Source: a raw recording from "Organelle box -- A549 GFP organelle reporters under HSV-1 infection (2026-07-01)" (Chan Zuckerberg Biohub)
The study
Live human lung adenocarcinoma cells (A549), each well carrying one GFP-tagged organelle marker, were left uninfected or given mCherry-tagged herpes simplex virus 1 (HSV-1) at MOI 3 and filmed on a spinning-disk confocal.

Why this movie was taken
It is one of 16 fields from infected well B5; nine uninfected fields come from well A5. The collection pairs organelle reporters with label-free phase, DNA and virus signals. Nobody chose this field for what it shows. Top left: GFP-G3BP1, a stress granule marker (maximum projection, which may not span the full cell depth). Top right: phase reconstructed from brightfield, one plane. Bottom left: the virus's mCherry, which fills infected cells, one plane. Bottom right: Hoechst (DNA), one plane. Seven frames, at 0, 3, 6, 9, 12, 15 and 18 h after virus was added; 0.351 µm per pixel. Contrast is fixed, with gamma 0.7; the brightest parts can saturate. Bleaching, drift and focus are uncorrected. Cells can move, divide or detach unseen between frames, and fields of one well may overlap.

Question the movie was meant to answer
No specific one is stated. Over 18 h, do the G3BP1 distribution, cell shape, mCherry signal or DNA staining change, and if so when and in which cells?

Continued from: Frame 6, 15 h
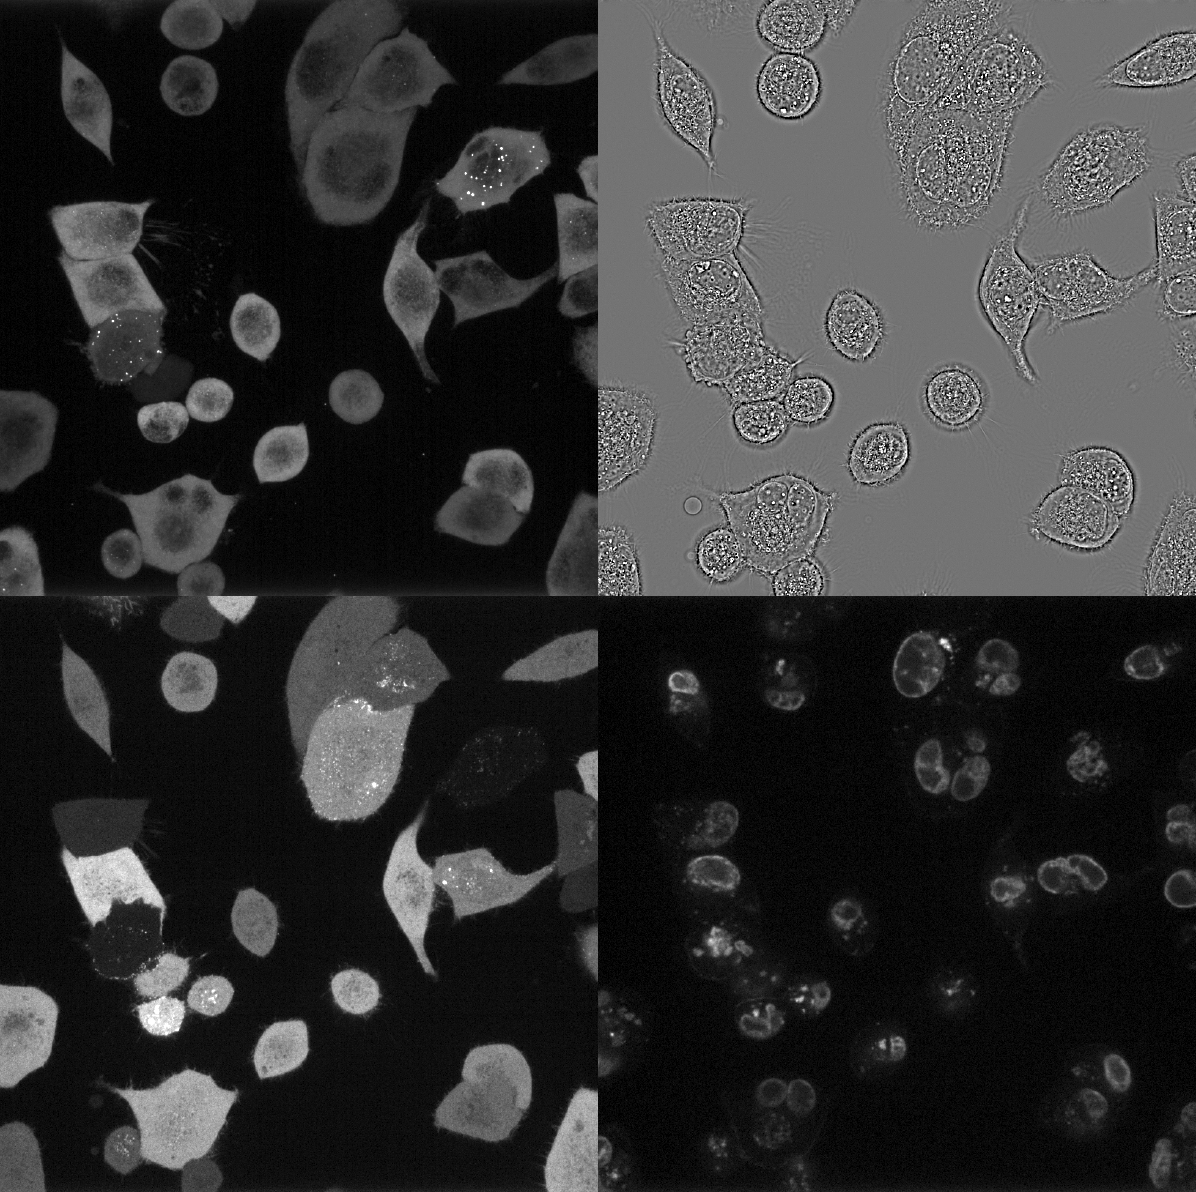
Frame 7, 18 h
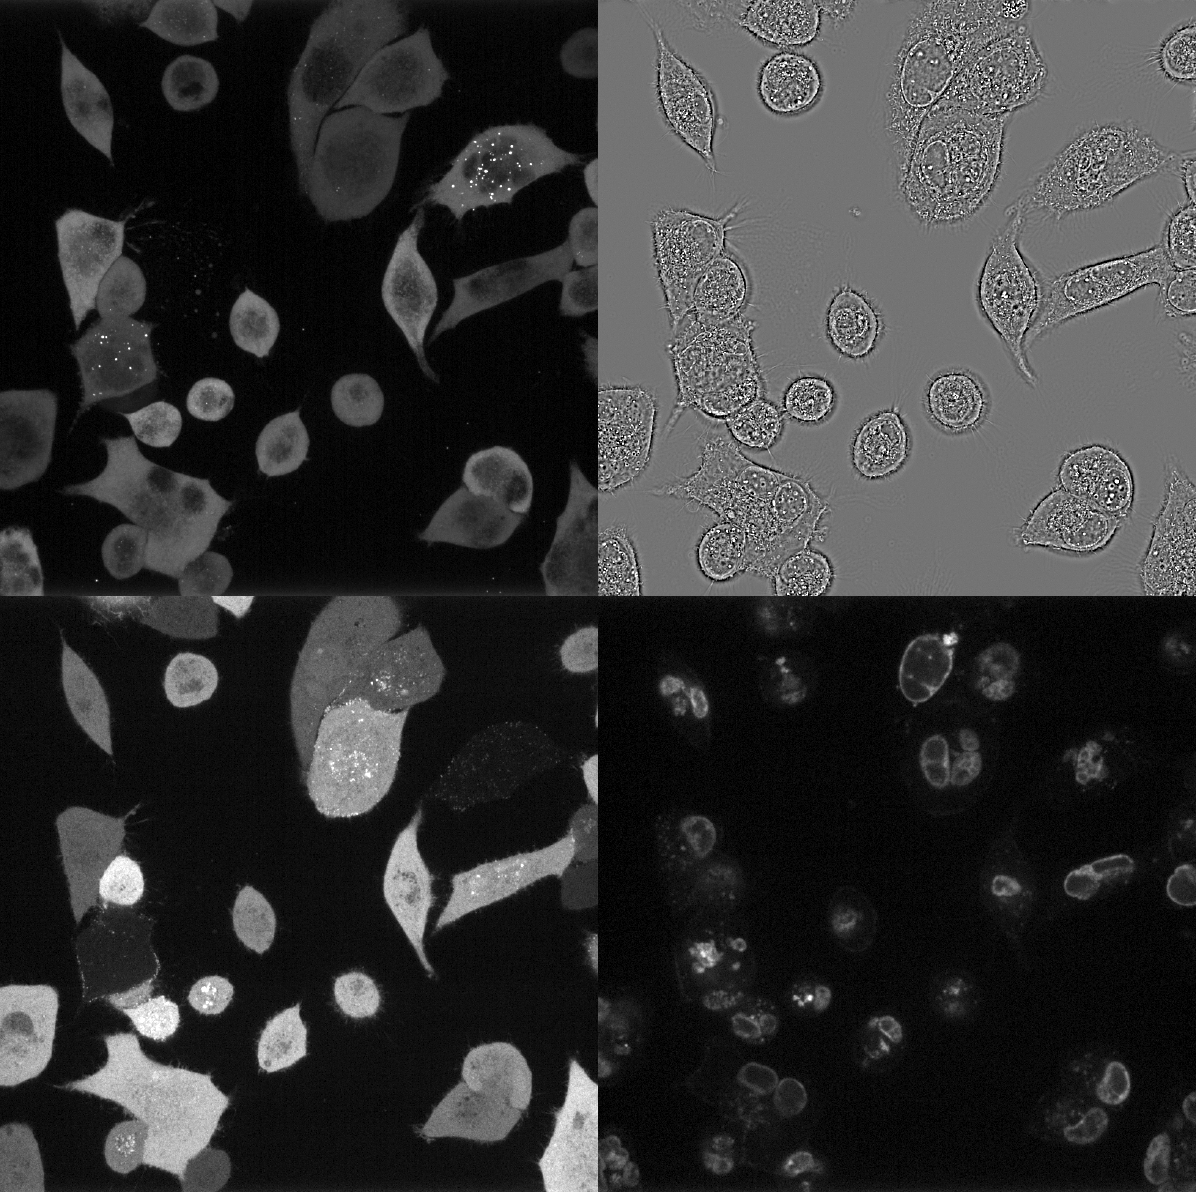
By 18 h two cells stand apart from the advancing infection. Both granule-rich cells keep bright G3BP1 puncta while spreading or extending, with even but weak mCherry, roughly 6- to 14-fold below the typical cell and little changed since 15 h. One has a cluster of small, bright Hoechst bodies, the other a many-lobed nucleus with several small dark holes; neither has the single smooth rim of many other cells, so advanced viral replication is unproven but not excluded. Causality could run either way: the virus may suppress granules, or translational arrest, perhaps through PKR, may hold back viral proteins. Stress from the nuclear damage itself is a further possibility, because granules can form without virus, as one cell in an uninfected field shows. Weak mCherry makes a stalled infection more likely than none, unless the reporter was taken up from neighbours.

Elsewhere infection advances. The G3BP1-rich cell in the left group has gained mCherry, and its strongly positive neighbour has contracted into a ball without forming puncta. The long cell in the upper cluster has a sharper Hoechst rim around a darker nuclear interior, as expected from chromatin margination.

Infected cells still remodel: the binucleate cell beside the spindle has stretched into a bar and brightened. In the probable fused cell, mCherry puncta now gather centrally, perhaps in endolysosomes, while its sharp borders argue against further fusion.

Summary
HSV-1 gene expression produces mCherry, while viral replication reorganises the nucleus. In other work, stress-induced translational arrest condenses G3BP1 into stress granules, and vhs-null virus triggers PKR and granules that wild-type virus limits [PMC6821131]. At 0 h these A549 cells were mostly spread, with largely diffuse G3BP1 and no detectable mCherry. Many contracted by 3 h, and by 6 h rounding or narrowing was nearly general, although only a few cells had clear mCherry. Cell cover fell from 73% of the field to 41% at 9 h, then levelled off. Expression reached most cells by 9 h and strengthened unevenly through 18 h. A Hoechst-poor hole appeared in one nucleus at 6 h, and from 9 h more nuclei acquired rims around darker interiors, consistent with replication compartments displacing host chromatin. G3BP1 stayed largely diffuse in strong expressers. A few cells with little or no mCherry formed transient puncta at 3–9 h. One granule-rich cell appeared by 12 h and a second by 15 h; both kept bright puncta to 18 h with weak mCherry that hardly rose. Shape remained dynamic, with some rounded cells spreading or elongating again.

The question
All four features changed, so the movie answers the descriptive question well. Contraction began by 3 h and was widespread at 6 h. mCherry appeared in a few cells at 6 h, in most at 9 h, and rose to 18 h. Hoechst rims were clear at 9 h and became more common later. Bright G3BP1 condensation was confined to a minority: early puncta were transient, whereas at 12–18 h it marked two low expressers. Two uninfected fields filmed on the same schedule spread to fill the view, kept dividing and gained no mCherry or comparable nuclear rims, so contraction and rims belong to the infected well; with one well each, this is support rather than proof. Granules are less specific, since one uninfected cell showed bright ones at 15 h. Median G3BP1 fell about 40% here, and by a third in another infected field, but not comparably in uninfected fields, so bleaching alone is unlikely; host shutoff or altered cell shape could contribute. Three-hour gaps leave some identities uncertain, and single planes can miss nuclei.

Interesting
1. Persistent bright G3BP1 granules mark cells whose mCherry stalls at a low level (12–18 h). Their even signal exceeds that of uninfected cells, so stalled infection is likelier than none, although reporter uptake is possible. In fibroblasts, antiviral signalling was confined to rare abortively infected cells [PMC6570482]. Viral suppression in the other cells, translational arrest in these two, or stress from their lobed or fragmented nuclei could explain the split. Another field of this well also has granule-rich low expressers, but numbers are small and some cells with intermediate mCherry hold sparse, fainter puncta. Test with PKR or G3BP1 knockout, vhs or Us11 mutants, and eIF4G/poly(A) RNA and ICP4 staining.

2. Two upper-cluster cells probably fused between 3 and 6 h: three Hoechst bodies share one outline, yet sharp mCherry borders with neighbours persist to 18 h. Early fusion could come from incoming virions or new glycoproteins, and later fusion may be limited. Confidence is moderate. Test with frequent imaging of mixed cytoplasmic labels, with gB-null virus or cycloheximide.

3. Nuclear remodelling and mCherry level do not scale simply: the long upper-cluster cell had a Hoechst rim at 9 h with weak mCherry, and the rim became striking by 18 h at only intermediate mCherry. Reporter level may therefore misjudge infection stage. Confidence is moderate, since thickness and focus affect both signals. Test by staining ICP8 and viral DNA in three-dimensional stacks.

